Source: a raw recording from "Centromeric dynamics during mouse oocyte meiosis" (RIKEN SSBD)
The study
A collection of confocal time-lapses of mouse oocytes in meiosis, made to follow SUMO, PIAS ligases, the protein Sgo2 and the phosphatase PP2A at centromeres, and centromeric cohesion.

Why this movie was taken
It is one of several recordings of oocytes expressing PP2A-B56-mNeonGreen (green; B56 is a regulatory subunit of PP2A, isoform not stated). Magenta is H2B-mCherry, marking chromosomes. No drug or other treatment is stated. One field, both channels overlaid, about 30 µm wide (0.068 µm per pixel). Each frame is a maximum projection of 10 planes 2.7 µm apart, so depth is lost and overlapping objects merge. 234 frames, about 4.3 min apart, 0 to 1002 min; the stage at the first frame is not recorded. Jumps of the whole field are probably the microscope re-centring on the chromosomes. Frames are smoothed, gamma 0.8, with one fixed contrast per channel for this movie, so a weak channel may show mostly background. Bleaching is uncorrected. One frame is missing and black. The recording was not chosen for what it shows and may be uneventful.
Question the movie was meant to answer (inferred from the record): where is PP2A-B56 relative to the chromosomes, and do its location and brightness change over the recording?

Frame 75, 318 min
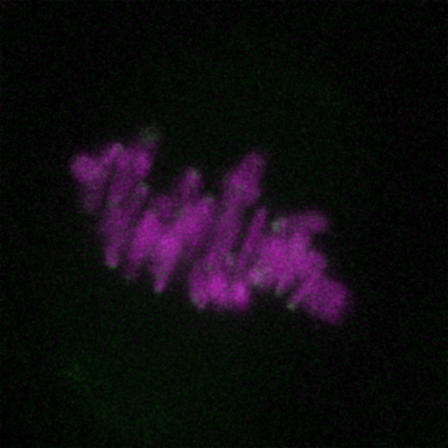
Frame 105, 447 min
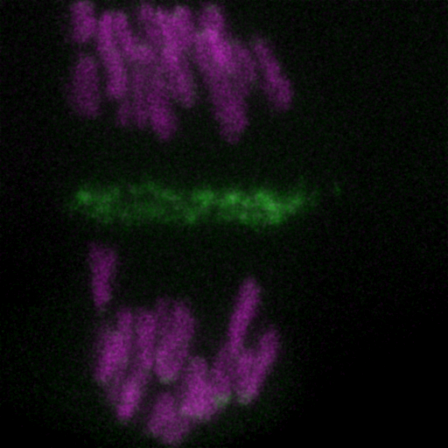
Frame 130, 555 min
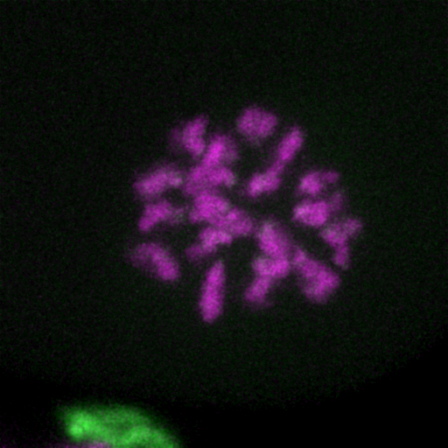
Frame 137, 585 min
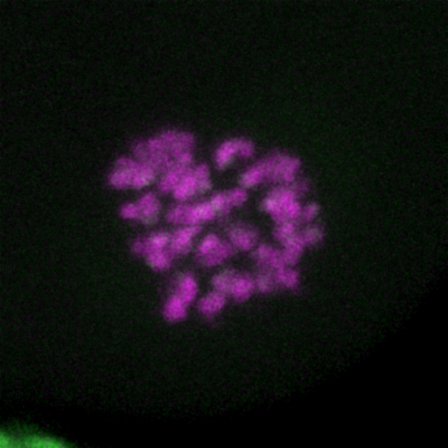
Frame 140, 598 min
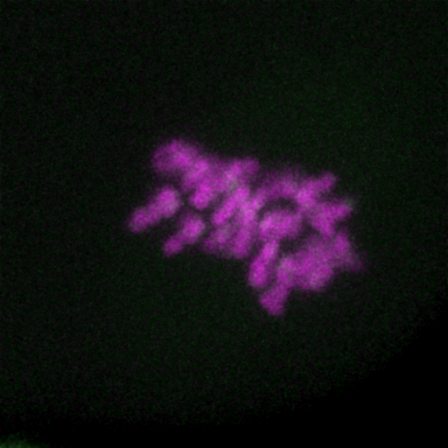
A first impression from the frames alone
PP2A-B56 appears at the anaphase I midzone within about one frame and becomes far brighter there than at any centromere. Seen: no midzone signal before homologues part. A row of separate dots is present at 443 min and a continuous band about 16 µm wide at 447 min; by 464 min it is narrower (about 8 µm) and much brighter. The chromosomal signal falls over the same period. Known: a KIF4A-PP2A-B56 complex works at the mitotic central spindle. Inference: anaphase may switch the main B56 partner from chromosome and centromere receptors to midzone motors, so that a pool usually discussed as a cohesin protector mainly serves the central spindle at this moment. The dots may be individual antiparallel microtubule bundles. It is not known whether the later brightening is compression by the ring or continued recruitment.

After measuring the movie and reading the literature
Cohesin-guarding phosphatase subunit builds up between separating chromosomes
In four of four mouse eggs, a fluorescent version of a phosphatase subunit best known for guarding chromosome cohesion appears within minutes as dots midway between the separating chromosomes and becomes far brighter there than on the chromosomes, although nothing in these movies shows what holds it there.

PP2A-B56 is usually discussed in oocytes as the phosphatase that shields centromeric cohesin. Three limits come first. There is no tag-only, binding-dead or endogenous control; nothing marks microtubules or candidate partners; and a test made for this revision overturned one of my own conclusions.

What is seen: in four of four oocytes, tagged B56 appears as separate dots on the midplane about one frame after homologues separate, then becomes a bright midbody. In the main movie nothing structured is there at frame 103, dots at 104, a continuous band at 105. At first the dots only match the brightest chromosome spots (0.9-1.7x); within roughly half an hour they exceed them several-fold in all four.

Chromosomal signal falls at the same time in four of four, to 47-59% relative to H2B. Contrary to my first version, centromere-like foci fall too, to about 21-44% of metaphase contrast, and partly return later. Clumping and loss of half the chromosomes from view must explain some of that. So the reader's idea of a switch fits the timing better than I had said, but no movement of protein between pools is shown, and the chromosomal loss looks too small to be the only supply.

Could projection have made this? Not the location or the dots, which repeat at different viewing angles. It can distort amounts: maximum projection is not additive, planes are 2.7 µm apart, and compression of a fixed pool can raise the projected total. In the main movie the rise from frame 106 to 109 is largely explainable that way. Recruitment rests on the early 1.7-fold rise without shortening and on one face-on oocyte that gains 1.9-2.2-fold while its disc shrinks. The other two cannot decide it.

Cause is untested. KIF4A is a leading candidate because it binds B56 apparently only off chromosomes, and Prc1 marks the same place in mouse oocytes. In C. elegans oocytes, however, BUB-1 does the recruiting.

The nearest paper opened, PMC7787666, already shows B56 on the anaphase I central spindle in worm oocytes; a 2025 review already proposes the switch to KIF4A. What is left is the mouse case and its time course. I found no mouse report in ten open-literature searches, but the probable source paper, Ding et al. 2018 (cited), could not be read and may show it. This is a robust new case of known behaviour. Endogenous B56 staining and an LxxIxE-binding-dead fusion would settle it.

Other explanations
1. Overexpression or tag sticking. For: exogenous expression (inferred; green rises through all four movies), no tag-only control. Against: dots appear on the open midzone before it narrows; PP2A-B56 subunits, including tagged ones, mark the C. elegans central spindle. About 15-20%.
2. Compression of a fixed pool. For: main-movie rise of 2.3x from frame 106 to 109 with 1.9x shortening is nearly what compression would give. Against: early rise without shortening; L2 face-on gain. About 20% for all of the brightening after the first two frames.
3. Transfer from chromosomes or centromeres (the reader's switch). For: diffuse signal and foci both fall as the midzone rises, 4 of 4. Against: a crude projected budget gives about 600 lost against 1400 to over 4000 gained (estimated), which would need another, probably cytoplasmic, source; but projections are not additive. Timing fits, transfer is not shown. About 25% as the main source.
4. Other recruiters (a Bub1-like motif as in C. elegans; RacGAP1, KIF14, GEF-H1 motifs). None tested. Together about 45%.
5. Bleed-through, bleaching or display artefact. Against: low red in the band, fixed contrast within each movie, clipping starts after the event, 4 of 4. Under 2%.

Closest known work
NEAREST OPENED: PMC7787666. In C. elegans oocytes at anaphase I, B56-alpha PPTR-1 is exclusively on the central spindle and B56-gamma PPTR-2 on central spindle and chromosomes, dependent on the BUB-1 LxxIxE motif. Same: subunit family, cell type, stage, place. Differs: species, holocentric chromosomes, and a prior midbivalent pool. LEFT AS NEW: only the mouse case and its time course.
Others: PMC7108865 (opened): cites Bastos, Cundell and Barr 2014 (not opened) for KIF4A-PP2A-B56 at the mitotic central spindle, and argues KIF4A binds B56 only off chromosomes. PMC12357305 (opened): review already proposing a shift from BubR1 to KIF4A in anaphase. PMC7072534 (opened): mouse oocyte PP2A-B56 review; passages returned do not report midzone B56. PMC7253481 (opened): Prc1 at the mouse oocyte anaphase I midzone. PMC3937256 (opened): AURKB/C at oocyte midbody. PMC4703885 (opened): RepoMan releases PP2A-B56 for PP1 in early anaphase, a possible reason for chromosomal loss. PMC6398977 (opened): B56 isoforms; my terms hit references only. PMC5432312 (opened): mouse oocyte B55-alpha, no midbody hits. PMC12436617 (opened): used for the citation.

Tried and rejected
My own first claim that centromeric foci persist: contradicted by a check and withdrawn. Main-movie 99.5th percentile (41, 31-33, 37-40) looked like persistence, but it mixes foci with diffuse signal. H2B bleed-through. Pre-anaphase equatorial pool (none). Clipping as cause (starts at frame 110). Dot counts 33, 73, 68, 89 include noise peaks, so no bundle number. L2 frames 92-95 out of focus or frame; L3 band at the edge; L9 touching the edge: not used as firm recruitment evidence. L2 frames 101-105 are 13-24% clipped and show no further rise with the simple threshold from 101, so the claimed later rise at constant area rests mainly on 100 to 101 and is not relied on. Cytoplasmic level dips at onset and recovers, but follows how much cytoplasm is in view, so it tests nothing about source.

